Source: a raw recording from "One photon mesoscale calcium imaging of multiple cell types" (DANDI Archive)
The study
The collection holds one-photon widefield calcium recordings of mouse dorsal cortex with GCaMP6 in one class of neuron: excitatory cells (awake and anaesthetised mice) or PV, SOM or VIP inhibitory interneurons (awake mice), so that cortex-wide activity can be compared across brain states and cell types.

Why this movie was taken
It is one recording of many, not chosen for what it shows, and may be uneventful. Awake mouse SLC06, GCaMP6 in excitatory neurons; no stimulus or behaviour is recorded. Both hemispheres are seen from above, front at the top; the picture may be mirrored. Left: fluorescence at 470 nm excitation, blood vessels dark. Right: 470 nm dF/F minus 395 nm (largely calcium-insensitive) dF/F, each against the pixel's median in this clip, from -1.7% (black) to +2.3% (white); brighter is more calcium. The signal is pooled; single cells are not resolved. Vessel-shaped changes and flicker outside the brain are residual blood or movement signals. Imaging was at 10 Hz with 3 raw frames averaged per frame: 200 frames, 0 to 59.7 s, an excerpt of a longer run. Smoothed; no motion or bleaching correction. Scale not reliably recorded.

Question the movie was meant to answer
How does pooled excitatory-neuron calcium vary over the dorsal cortex and over time in an awake mouse, and how do the two hemispheres compare?

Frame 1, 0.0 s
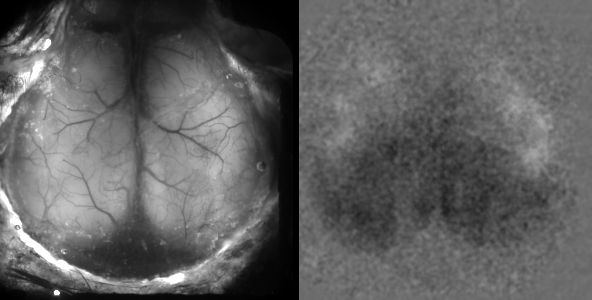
The dorsal cortex of an awake mouse lies exposed here, its two hemispheres meeting at the midline beneath a large venous sinus, with surface vessels branching over motor cortex in front, somatosensory cortex to the side, and retrosplenial and visual cortex behind. Excitatory neurons carry GCaMP6. When they spike, calcium enters and the sensor brightens, so each point pools many cell bodies, dendrites and axons, weighted toward the upper layers, and trails spiking by some hundred milliseconds or more. In other awake mice, callosal fibres, shared thalamic input and arousal-linked neuromodulators keep matching areas largely synchronous, while whisking or other movement can recruit broad areas. The recording asks how such spontaneous activity spreads, and how closely the hemispheres agree.

At the start, posterior and medial cortex sits below its own median calcium on both sides, probably including visual and retrosplenial areas, so its excitatory neurons are likely in a relatively quiet phase. Lateral and frontolateral cortex is at or modestly above its median, probably over somatosensory areas. This elevation is stronger and more continuous in the picture-right hemisphere, extending back along its lateral side, so the shared front-to-back pattern is bilateral but unequal. One frame cannot show whether activity is rising or falling, and imperfectly removed blood signal could contribute.

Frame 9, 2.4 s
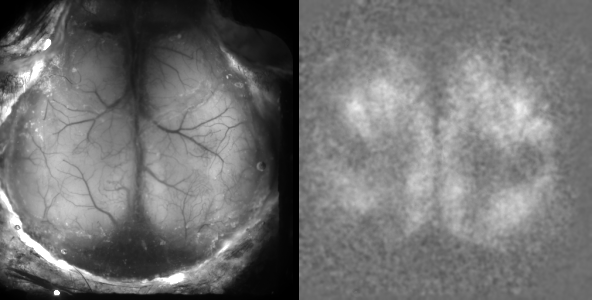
Excitatory activity has moved across the cortex in turn rather than rising everywhere at once. At 0.6 s picture-left posterior cortex was raised briefly, largely without its counterpart. The paired lateral patches, probably somatosensory, strengthened by 0.9 s, more on the picture-right side. They then faded, and by 1.5 s much of that lateral cortex had dropped below its median, more deeply on the picture-right side. Meanwhile the quiet posterior cortex recovered, first beside the midline (probably retrosplenial) from about 1.2 s, then across probable visual cortex by 1.8 s, when a picture-left frontal patch also rose. By 2.4 s frontal and frontolateral cortex had joined on both sides within about 0.3 s, leaving a less active island on each side, probably posterior somatosensory cortex.

The matching map in both hemispheres suggests callosal coupling or shared thalamic and arousal drive. The rapid frontal recruitment could accompany a movement, though none was recorded. Dark midline sinus and vein shapes at 0.3 to 1.2 s are probably blood residue, so medial signal then is unreliable; the later broad patches do not follow vessels.

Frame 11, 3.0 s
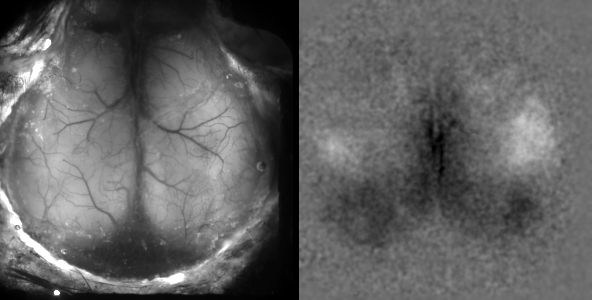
The broad excitatory wave has collapsed, leaving activity concentrated in paired lateral patches, probably somatosensory cortex. By 2.7 s frontal and posterior areas had lost most of their elevation, suggesting that many neurons stopped firing together, through recurrent inhibition or withdrawal of shared drive. The picture-right lateral cortex stayed active and tightened into a strong patch by 3.0 s, partly filling the island that was quiet at 2.4 s. Its smaller, weaker counterpart rose only after 2.7 s, so the hemispheres share a map but differ in strength and probably timing.

Probable visual cortex meanwhile fell below its median on both sides, first on the picture-left. This lateral-high, posterior-low arrangement resembles the opening frames, hinting that cortex revisits a preferred network state, although two occurrences do not establish a rhythm. Vessel-shaped darkening along the midline indicates blood or motion residue, so the neighbouring medial decline is uncertain; delayed blood inflow could also deepen the posterior drop.

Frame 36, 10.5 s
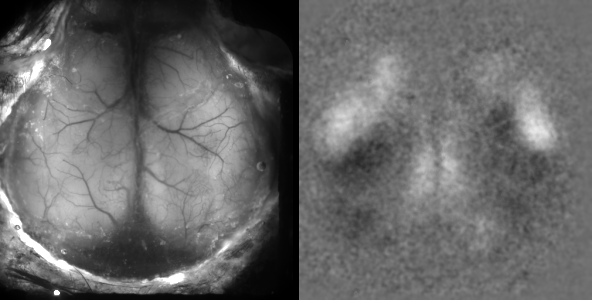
Excitatory activity keeps reorganising within about a second, recruiting different networks rather than repeating one wave. By 4.2 s paired strips beside the midline, probably retrosplenial cortex, had recovered along with visual cortex. Much of the cortex then quietened by 5.4 s; posterior-medial cortex was low on both sides at 8.1 s and most of the dorsal cortex at 9.0 s.

Visual cortex led the exit from that quiet. At 9.3 s probable visual and somatosensory areas rose together, and by 9.6 s visual cortex burst on both sides, reaching the display ceiling on the picture-left and more weakly on the picture-right. By 9.9 s only the picture-left side stayed raised. A shared drive therefore can end at different times in the two hemispheres, perhaps through unequal retinal or recurrent input.

By 10.5 s activity has shifted into paired frontolateral bands, probably mouth or forelimb somatosensory cortex and adjoining motor cortex, while retrosplenial cortex is raised again, perhaps during an unrecorded movement. Cortex just behind and medial to the bands is below its median, perhaps through surround inhibition. The picture-left band extends further forward, so the earlier picture-right dominance is not fixed. The midline dips at 9.3 and 9.6 s follow vessels and are probably residual blood.

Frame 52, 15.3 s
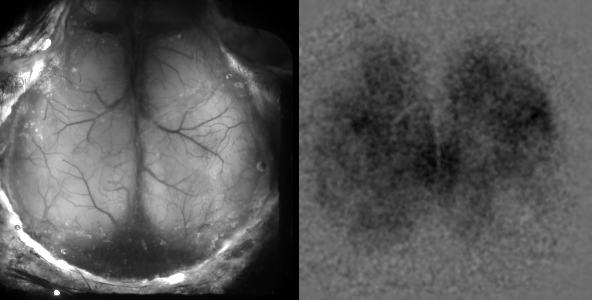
Excitatory neurons have fallen quiet together across most of both hemispheres by 15.3 s, the second such lapse in two seconds. Probable frontal, somatosensory and retrosplenial cortex are all below their medians, while part of picture-right visual cortex stays closer to its median. A brief loss of shared thalamic or arousal drive, or synchronous recurrent inhibition, could explain this breadth.

The first broad quiet came at 13.5 s and became deepest in frontolateral cortex at 13.8 s, more on the picture-right. Retrosplenial cortex then broke out of it strongly and symmetrically at 14.1 s, while picture-right lateral cortex stayed low. By 14.4 s compact, closely matched lateral patches, probably one body-part map in somatosensory cortex, joined it. They stayed active to 15.0 s, but retrosplenial cortex had already dropped. Recovery therefore passed from medial to lateral cortex and failed within about a second.

Lower cortex lay just medial to the patches at 14.4 s, as it flanked the earlier bands, which fits surround inhibition without proving it. Medial and lateral cortex were opposed at 11.4 and 12.9 s but not at 14.4 or 15.3 s, so their relationship is flexible. Vessel-shaped midline traces make some medial dips partly suspect as blood residue.

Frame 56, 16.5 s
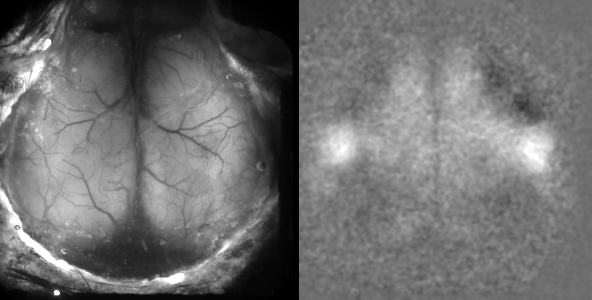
Excitatory neurons leave the shared quiet in steps, and the first step is one-sided. At 15.6 s a compact patch of picture-right lateral cortex, probably whisker or nearby somatosensory cortex, activates alone while its counterpart stays low. By 15.9 s both sites are below their medians, so a local burst, perhaps from one-sided sensory input, can end without visibly recruiting its partner; recurrent inhibition probably helps stop it.

The next activation is bilateral. Paired strips beside the midline, probably retrosplenial cortex, rise at 16.2 s as the lateral patches begin to appear, more clearly on the picture-left. By 16.5 s the patches are strong and well matched, the strips have weakened, and medial frontal cortex, probably secondary motor, has joined. This sequence resembles linked sensory and motor circuits re-engaging, perhaps with whisking.

Only a narrow picture-right frontolateral strip remains low, while its counterpart has returned to about its median. Cortex medial to the patches is now raised, which weakens my surround-inhibition idea. The dark midline line follows the sinus.

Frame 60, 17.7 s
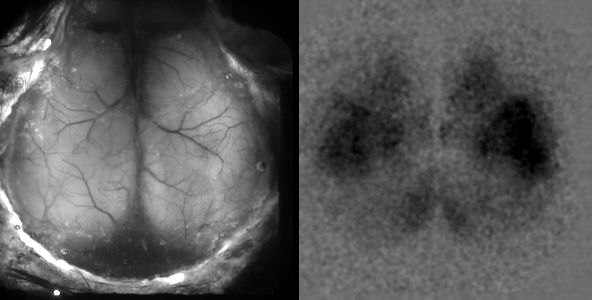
Excitatory activity passes from somatosensory to medial and then visual cortex before most of the dorsal cortex falls quiet. By 16.8 s the paired lateral patches are gone and their sites are below their medians, while retrosplenial strips and frontolateral bands rise. So fast a reversal suggests that firing stopped abruptly, probably through recurrent inhibition or loss of thalamic drive; delayed blood inflow alone would be too slow.

By 17.1 s elevation spans midline and probable visual cortex, and somatosensory cortex partly recovers, more on the picture-left. At 17.4 s visual cortex stays modestly raised as retrosplenial cortex drops and both somatosensory regions sink deeply. By 17.7 s the low reaches frontal cortex and is deepest in picture-right somatosensory cortex.

The order is closely bilateral, favouring shared drive or callosal coupling, with unequal depth. Blood inflow after the 16.5 s burst could deepen the late lateral trough, and the midline sinus trace reverses, marking residual blood or motion signal.

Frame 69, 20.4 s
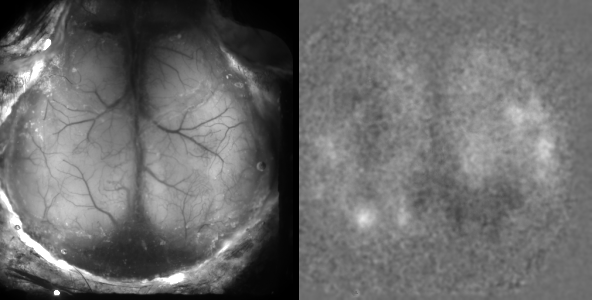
Excitatory activity shifts from closely paired to hemisphere-specific patterns. While somatosensory cortex is still low at 18.0 s, matched posterior-medial strips activate, probably where retrosplenial meets visual cortex. By 18.6 s activity spans parietal and visual cortex on both sides, but frontal cortex stays low. A second broad quiet follows at 19.2 s, so shared drive probably fluctuates rather than recovering steadily.

Recovery is then unequal. A picture-left lateral patch activates alone at 19.5 s and is below its median by 19.8 s, as activity appears further forward and medially. Picture-right cortex instead forms an oblique band beside a deep lateral low, and by 20.4 s that lateral cortex is active too. One-sided bursts therefore occur in either hemisphere.

Two compact foci also appear in picture-left posterior cortex, while its counterpart is low. They may be linked sites in primary and medial higher visual cortex; one-sided input or local recurrent firing could explain them, and callosal coupling evidently need not recruit the other side.

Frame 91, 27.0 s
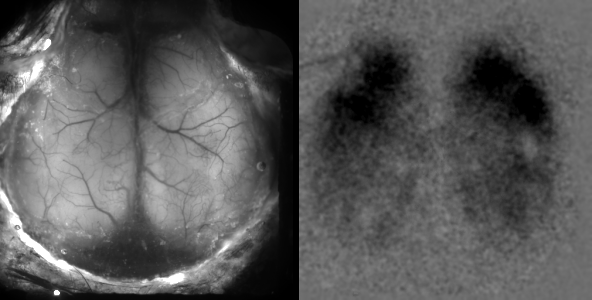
Excitatory neurons in frontal and frontolateral cortex swing from strong shared activity at 24.9 s to the deepest low noted so far at 27.0 s, in closely matched bands probably covering motor and mouth or forelimb somatosensory cortex.

Earlier, the sensory-motor arrangement of 16.5 s returned. Small lateral patches, stronger picture-left, appeared at 22.5 s while retrosplenial cortex was low. By 22.8 s both patches reached the display ceiling, with discrete medial frontal foci, and retrosplenial cortex had switched to raised. By 23.1 s most of this had ended, and by 23.7 s lateral and retrosplenial cortex were low while more medial patches, probably limb somatosensory, were raised.

Retrosplenial cortex rose first at 24.3 s, then frontolateral bands from 24.6 s, and by 24.9 s both were active together, as at 10.5 s. Frontolateral cortex dropped by 25.5 s, recovered briefly at 25.8 s with parietal and visual cortex, and was low again from 26.1 s, while lateral patches fired at 26.4 s. The 27.0 s low is therefore the last of several dips, perhaps from fluctuating thalamic or arousal drive or inhibition; blood inflow after 24.9 s could exaggerate some of them. A small picture-right lateral site stays near its median, so the quiet is not uniform.

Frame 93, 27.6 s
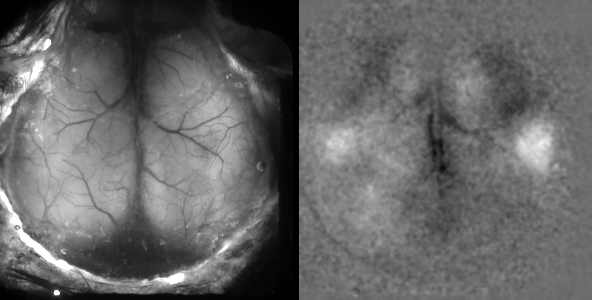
Excitatory neurons leave the frontal quiet through somatosensory cortex first. The picture-right lateral site that stayed near its median at 27.0 s becomes a strong compact patch by 27.3 s, probably in whisker or nearby somatosensory cortex. Its partner starts weakly and strengthens by 27.6 s but stays smaller, so the burst is shared but unequal.

Medial frontal cortex, probably motor, rises just above its median by 27.6 s, while frontolateral cortex remains low mainly on the picture-right. This resembles 16.5 and 22.8 s and strengthens the idea of a recurring sensory-motor network. In other mice, stimulating whisker somatosensory cortex excites whisker motor cortex within about 20 ms, then inhibits it, with a rebound 200 to 300 ms later [PMC5196025]. The 0.3 s lag here could fit release from inhibition, or returning thalamic drive, perhaps with whisking.

Picture-left visual cortex activates without its counterpart at 27.3 s and is already fading by 27.6 s, another one-sided burst. Much of the frontal low lifts within 0.6 s, suggesting it was mainly neuronal rather than slow blood inflow. The dark midline follows the sinus and a vein, so medial cortex there is unreadable.

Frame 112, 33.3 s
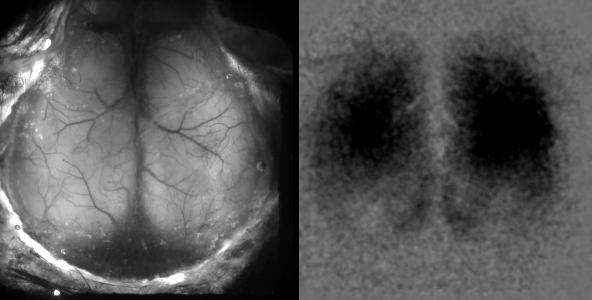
Excitatory neurons across probable somatosensory and motor cortex fall into the deepest shared quiet yet by 33.3 s. It is larger on the picture-right, where the signal reaches the display floor, while visual cortex is less affected.

The path here was a series of bursts and lapses. A broad low at 27.9 s, deepest in retrosplenial cortex, ended the previous burst except at the picture-right lateral patch. Small, even patches returned at 28.5 s, and a second broad low covered somatosensory and posterior-medial cortex at 29.4 s. Medial strips recovered by 30.6 s, and at 30.9 s lateral patches, medial frontal and retrosplenial cortex were active together, strongest picture-right. At 32.1 s frontolateral bands and retrosplenial cortex burst strongly on both sides, as at 24.9 s, then gave way to parietal-retrosplenial activity at 32.4 s.

Frontolateral cortex was already deeply low at 32.7 s, 0.6 s after its burst, and the low spread back and medially by 33.3 s. The 395 nm reference, inferred from raw 470 nm fluorescence minus the corrected signal, had fallen by 2 to 3% there, as expected when active cortex fills with blood. Imperfect correction could therefore deepen this quiet, on top of withdrawn thalamic drive or inhibition.

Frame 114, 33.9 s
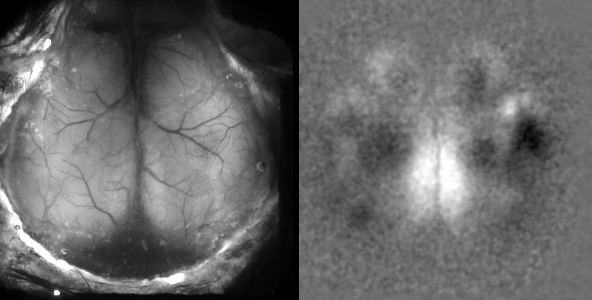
Excitatory neurons come out of the deep quiet mainly through retrosplenial cortex, whose two sides activate together while parts of somatosensory cortex stay low. By 33.6 s the low has eased, more on the picture-left, and medial cortex is slightly raised. By 33.9 s strong, closely matched strips flank the midline, too broad to be vessels, with the sinus a thin dark line between them. Shared anterior thalamic or hippocampal-related input, reinforced by callosal fibres, could recruit both sides, but this is a guess.

Somatosensory recovery is unequal. A small picture-left lateral site stands out at its median at 33.6 s. On the picture-right, a compact frontolateral patch then activates beside a persistent lateral low, perhaps because neighbouring body-part maps receive different input or local inhibition.

This retrosplenial-led exit resembles 14.1 and 18.0 s more than 27.6 s, so recovery has no fixed route. Frontolateral cortex recovers within 0.6 s while its 395 nm reference is still below its median, which suggests that returning activity, rather than clearing blood, lifts much of the low.

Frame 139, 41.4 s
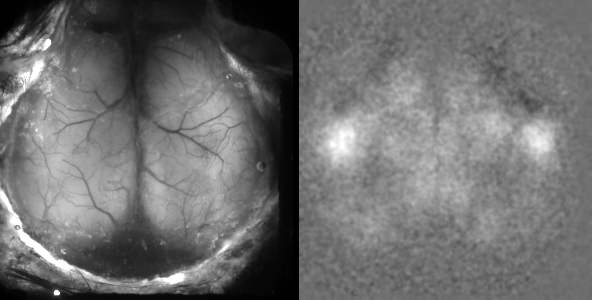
Excitatory neurons pass through alternating medial, lateral and posterior arrangements before a focused, bilateral sensory-motor burst. Retrosplenial cortex stays active while lateral cortex sinks again at 34.2 s, frontolateral bands rise at 34.8 s, and by 35.1 s activity spans both hemispheres, strongest in retrosplenial and picture-right lateral cortex. Arousal or movement could drive so broad a rise. Raw 470 nm fluorescence rose to about 1.2% above its cortex-wide median while the inferred 395 nm reference was within 0.2% of its own, so blood probably explains little of the average rise.

By 36.3 s frontal and lateral cortex are low with midline cortex spared. Paired somatosensory regions are active by 37.2 s. Visual areas are then low at 37.8 and 39.0 s, and retrosplenial cortex at 38.4 s, so regions probably follow different inputs. A strong paired lateral and frontolateral activation at 39.9 s ends within 0.3 s, leaving weak foci only on the picture-right.

By 41.4 s matched lateral patches, probably whisker somatosensory cortex, are strongly active, with medial frontal and retrosplenial cortex raised and only a narrow picture-right frontolateral strip low. This arrangement, seen at 16.5, 22.8 and 27.6 s, supports a recurring network, perhaps whisking-related, that need not follow a deep quiet.

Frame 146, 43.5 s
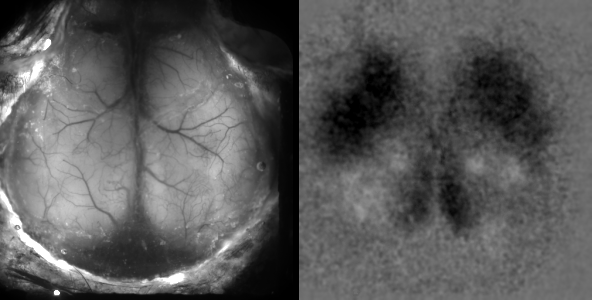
Excitatory neurons complete the sensory-motor burst, spread activity over most of the cortex, then fall quiet in front while posterior cortex takes over. At 41.7 s the lateral patches reach the display ceiling and two compact medial frontal foci join them. Such discrete, matched pairs strengthen the case for linked whisker somatosensory and motor cortex, perhaps during whisking. The patches have faded by 42.0 s, while medial frontal cortex stays modestly raised.

A second, broader wave follows. At 42.3 s activity spans both hemispheres, strongest in frontal and frontolateral cortex, and by 42.6 s it has ended and the patch sites are below their medians. Recurrent inhibition or lost thalamic drive probably stops both events. The picture-left patch's 395 nm reference has dropped by over 1% within 0.6 s of its burst, probably as active tissue fills with blood.

By 43.2 s paired posterior patches, probably visual and parietal cortex, are active while frontolateral cortex drops. By 43.5 s that low is deep on both sides and paired retrosplenial strips have joined it, leaving weak parietal-visual foci. Imperfectly corrected blood may deepen the frontolateral low, whose reference is also depressed, but not the retrosplenial one, whose reference is at or above its median.

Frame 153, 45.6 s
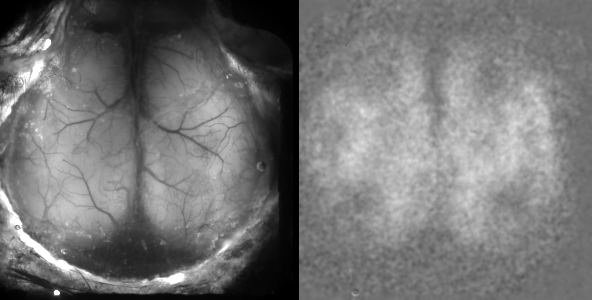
Excitatory neurons hold a deep, bilateral frontolateral quiet for over a second, then re-engage across most of the dorsal cortex. The low partly lifts at 43.8 s, returns at 44.1 s and stays at the display floor at 44.4 s. The inferred 395 nm reference recovers steadily over the same frames, so blood cannot readily explain the relapse; fluctuating thalamic drive or renewed inhibition is more likely. Visual cortex stays partly independent, with paired foci at 44.1 s that persist weakly, mainly on the picture-left, at 44.4 s.

Re-engagement begins at 44.7 s, when small lateral patches on both sides and parietal-retrosplenial cortex become active while frontolateral cortex is still deeply low. By 45.0 s each low has split into frontal and lateral remnants, so neighbouring motor and somatosensory areas probably recover at different rates. At 45.3 s parietal-retrosplenial cortex and a picture-right lateral patch are active while posterior visual cortex dips.

Within 0.3 s, activity then spans both hemispheres, weaker in paired posterolateral islands. Arousal or movement could supply this common drive, but neither was recorded, and the dark sinus trace shows some blood residue.

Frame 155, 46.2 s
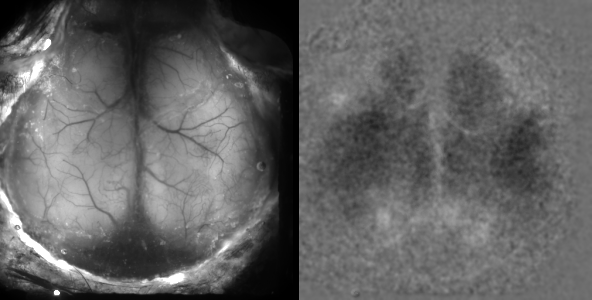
The broad excitatory activation ends region by region. By 45.9 s only paired frontolateral bands, probably mouth or forelimb somatosensory cortex, stay active, larger and stronger on the picture-right, while retrosplenial strips fall below their medians, also deeper on that side. Frontolateral and retrosplenial cortex were raised together at 10.5, 24.9 and 32.1 s, so their coupling is evidently flexible.

By 46.2 s the bands have faded to small remnants. Paired frontal and lateral regions, probably motor and somatosensory, become quiet as the retrosplenial low eases and weak, matched parietal-visual foci appear. Recurrent inhibition or withdrawn thalamic or arousal drive could silence sensory-motor cortex while separate input sustains posterior cortex.

The rise at 45.6 s came and went within about 0.6 s. Raw 470 nm fluorescence itself rose by about 0.7% across the cortex and then fell by about 0.8%, larger than the 0.2 to 0.3% changes in the inferred 395 nm reference. Most of the re-engagement was therefore probably neuronal, although the reference change added to both the rise and the drop. The sinus trace reverses from dark to bright by 46.2 s, marking residual blood near the midline.

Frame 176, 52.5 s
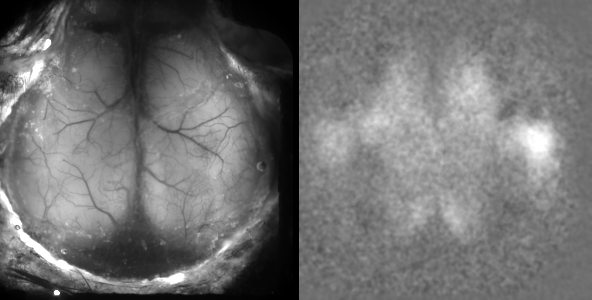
Excitatory neurons alternate between medial and lateral networks before the sensory-motor arrangement returns, now accompanied by posterior activity. Lateral patches fire at 46.8 s, stronger on the picture-right, and by 47.4 s the low is centred on retrosplenial cortex. At 48.0 s frontolateral bands burst to the display ceiling on both sides, yet by 48.3 s frontal and lateral cortex is low. At 48.6 s retrosplenial cortex, a picture-left lateral patch and a compact picture-right frontolateral patch are active together, so one drive can recruit unmatched sites.

Paired bands, probably posterior somatosensory and parietal cortex, are active at 49.2 s with visual cortex. Frontal and lateral cortex then drops abruptly at 49.8 s, deepest on the picture-right, and eases by 51.0 s, when weak frontolateral bands rise and retrosplenial and picture-left posterior cortex are low. A second lateral low at 51.9 s accompanies raised retrosplenial strips.

By 52.5 s the picture-right lateral patch, probably whisker somatosensory cortex, reaches the display ceiling; its partner is weaker. Medial frontal and posterior-medial cortex join on both sides. Its unequal strength suggests one-sided sensory input added to shared drive, perhaps during whisking.

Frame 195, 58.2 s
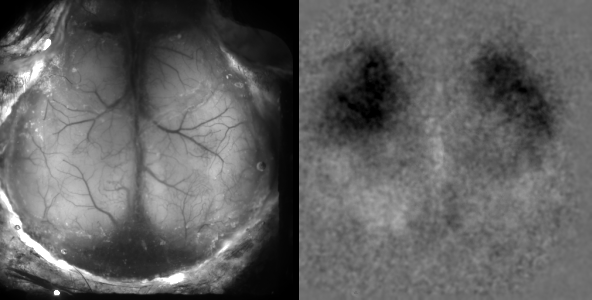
Excitatory neurons in visual cortex produce the largest burst yet, strong in both hemispheres but ending unequally. Lateral cortex is broadly active on both sides at 53.1 s, retrosplenial cortex drops by 53.4 s, and picture-right visual cortex leads at 54.0 to 54.3 s. At 54.6 s both visual areas reach the display ceiling. By 54.9 s the picture-right side has largely faded, while a compact picture-left patch stays strong through 55.2 s. In rodents, callosal terminals concentrate near the vertical-meridian border of primary visual cortex [PMC3388387], so separate retinal or local recurrent input could sustain one side.

The patch appears bright until 56.1 s, but from 55.5 s raw 470 nm fluorescence there is near its median while the inferred 395 nm reference is about 2% low. Haemoglobin probably absorbs more at 395 than at 470 nm, so blood entering active cortex may exaggerate this late persistence.

Frontolateral bands activate with it at 55.5 s and stay active to 57.0 s. Their decline starts on the picture-left by 57.3 s, lateral patches fire at 57.9 s, and the low is deep bilaterally by 58.2 s, larger on the picture-left. The reference is about equally depressed on both sides, so blood alone does not explain that difference. Sinus and vein traces at 54.3 s make the retrosplenial low partly suspect.

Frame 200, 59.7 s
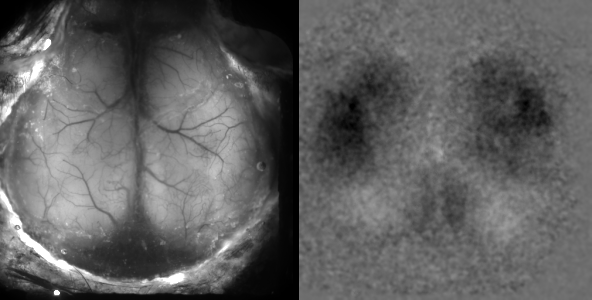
Excitatory neurons in sensory-motor cortex flip between quiet and brief bursts, while posterior cortex holds a steadier pattern. The frontolateral low largely lifts at 58.5 s as probable whisker somatosensory cortex activates, mainly picture-right. It returns at 58.8 s, leaving only a small picture-left lateral patch. By 59.4 s it has lifted again around another lateral burst, strongest picture-right, and by 59.7 s both patch sites are low, with the trough now further lateral and back.

The inferred 395 nm reference stays low and changes slowly through these reversals, which therefore fit fluctuating thalamic drive and recurrent inhibition better than blood inflow. Frames 0.3 s apart may miss a faster rhythm, so two bursts 0.9 s apart do not define one.

Probable visual cortex stays modestly raised, first mainly picture-left and then as matched patches by 59.4 s, so its earlier one-sidedness is temporary. The picture-left part is uncertain, because its raw 470 nm fluorescence is slightly below median and the rise depends on correcting for blood that followed the earlier burst. Paired retrosplenial strips are low from 58.5 s, suggesting separate control, though nearby sinus residue adds doubt. The hemispheres therefore end sharing a map but differing in burst strength and timing.

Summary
Excitatory neurons across the dorsal cortex work as linked regional networks, with thalamic input, arousal and callosal fibres probably supplying shared drive, and recurrent inhibition probably helping to end bursts. Activity rarely kept one arrangement for more than a second. Early activity moved from lateral to posterior, then frontal cortex (0.9 to 2.4 s). Paired lateral patches, probably whisker somatosensory cortex, burst with medial frontal cortex at 16.5, 22.8, 27.6, 30.9, 41.7 and 52.5 s, the compact burst usually fading within a second. At other times frontolateral bands led (10.5, 24.9, 32.1, 48.0 s), retrosplenial strips did (14.1, 33.9 s), or visual cortex did (9.6, 43.2 s and, largest of all, 54.6 s). Broad quiet interrupted these patterns, including at 13.5, 15.3, 27.0, 33.3, 44.1 and 49.8 s, and recovery took different routes. Broad rises at 35.1, 42.3 and 45.6 s may reflect arousal or movement. Raw 470 nm fluorescence rose in each, so they were probably mainly calcium. Active areas also lost reference signal about 0.6 to 1.2 s after bursts, as expected when neurons draw in blood. The clip ends with somatosensory, motor and retrosplenial cortex low and matched visual patches modestly raised (59.7 s).

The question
The movie answers this partly. Pooled calcium changes as regional patterns, often within 0.3 s: the corrected signal is less alike from frame to frame (mean correlation 0.33) than in two other awake mice (0.57 and 0.64). The hemispheres usually share a mirrored map. Left-right correlation was 0.97 in retrosplenial, 0.93 in medial frontal, 0.90 in frontolateral, 0.75 in lateral and 0.63 in visual regions. Scattered light probably raises the values nearest the midline, but other mice also show a decline away from it and less bilateral monocular visual cortex [PMC6510533]. The sides often differ in strength (27.6, 52.5 s), and occasionally one activates alone: picture-right lateral cortex at 15.6 s, picture-left at 19.5 s. Picture-right lateral bursts and frontolateral lows were usually stronger. Causes are unknown without behaviour. The image shows no measurable sideways shift, so residual blood, mainly near the midline and after strong bursts, is the likelier artefact.

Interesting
1. Lateral patches and medial frontal cortex activate together repeatedly (same-frame correlation 0.75). This could be a whisker sensory-motor network. I am confident of the pattern, but not of its cause or area identities. Frontolateral cortex is low in some of these bursts but not in all. Whisker video, sensory mapping and silencing either area would test it.

2. Visual cortex burst on both sides at 9.6 and 54.6 s, but the picture-left side stayed active after the picture-right had fallen (9.9, 55.2 s). Callosal coupling may depend on retinotopic position or state. I am moderately confident of this difference to 55.2 s; apparent persistence to 56.1 s may be exaggerated by blood. Retinotopic mapping, eye tracking and recordings in darkness would help.

3. Frontolateral quiet can deepen, lift and return within 0.3 s steps (43.5 to 44.4, 58.2 to 58.8 s), while the blood-sensitive reference changes slowly. Active inhibition or lost thalamic drive is likelier than blood, but I cannot choose between them. Blood may still exaggerate depth, most at 33.3 s. Interneuron imaging, thalamic recordings and faster imaging could separate them.

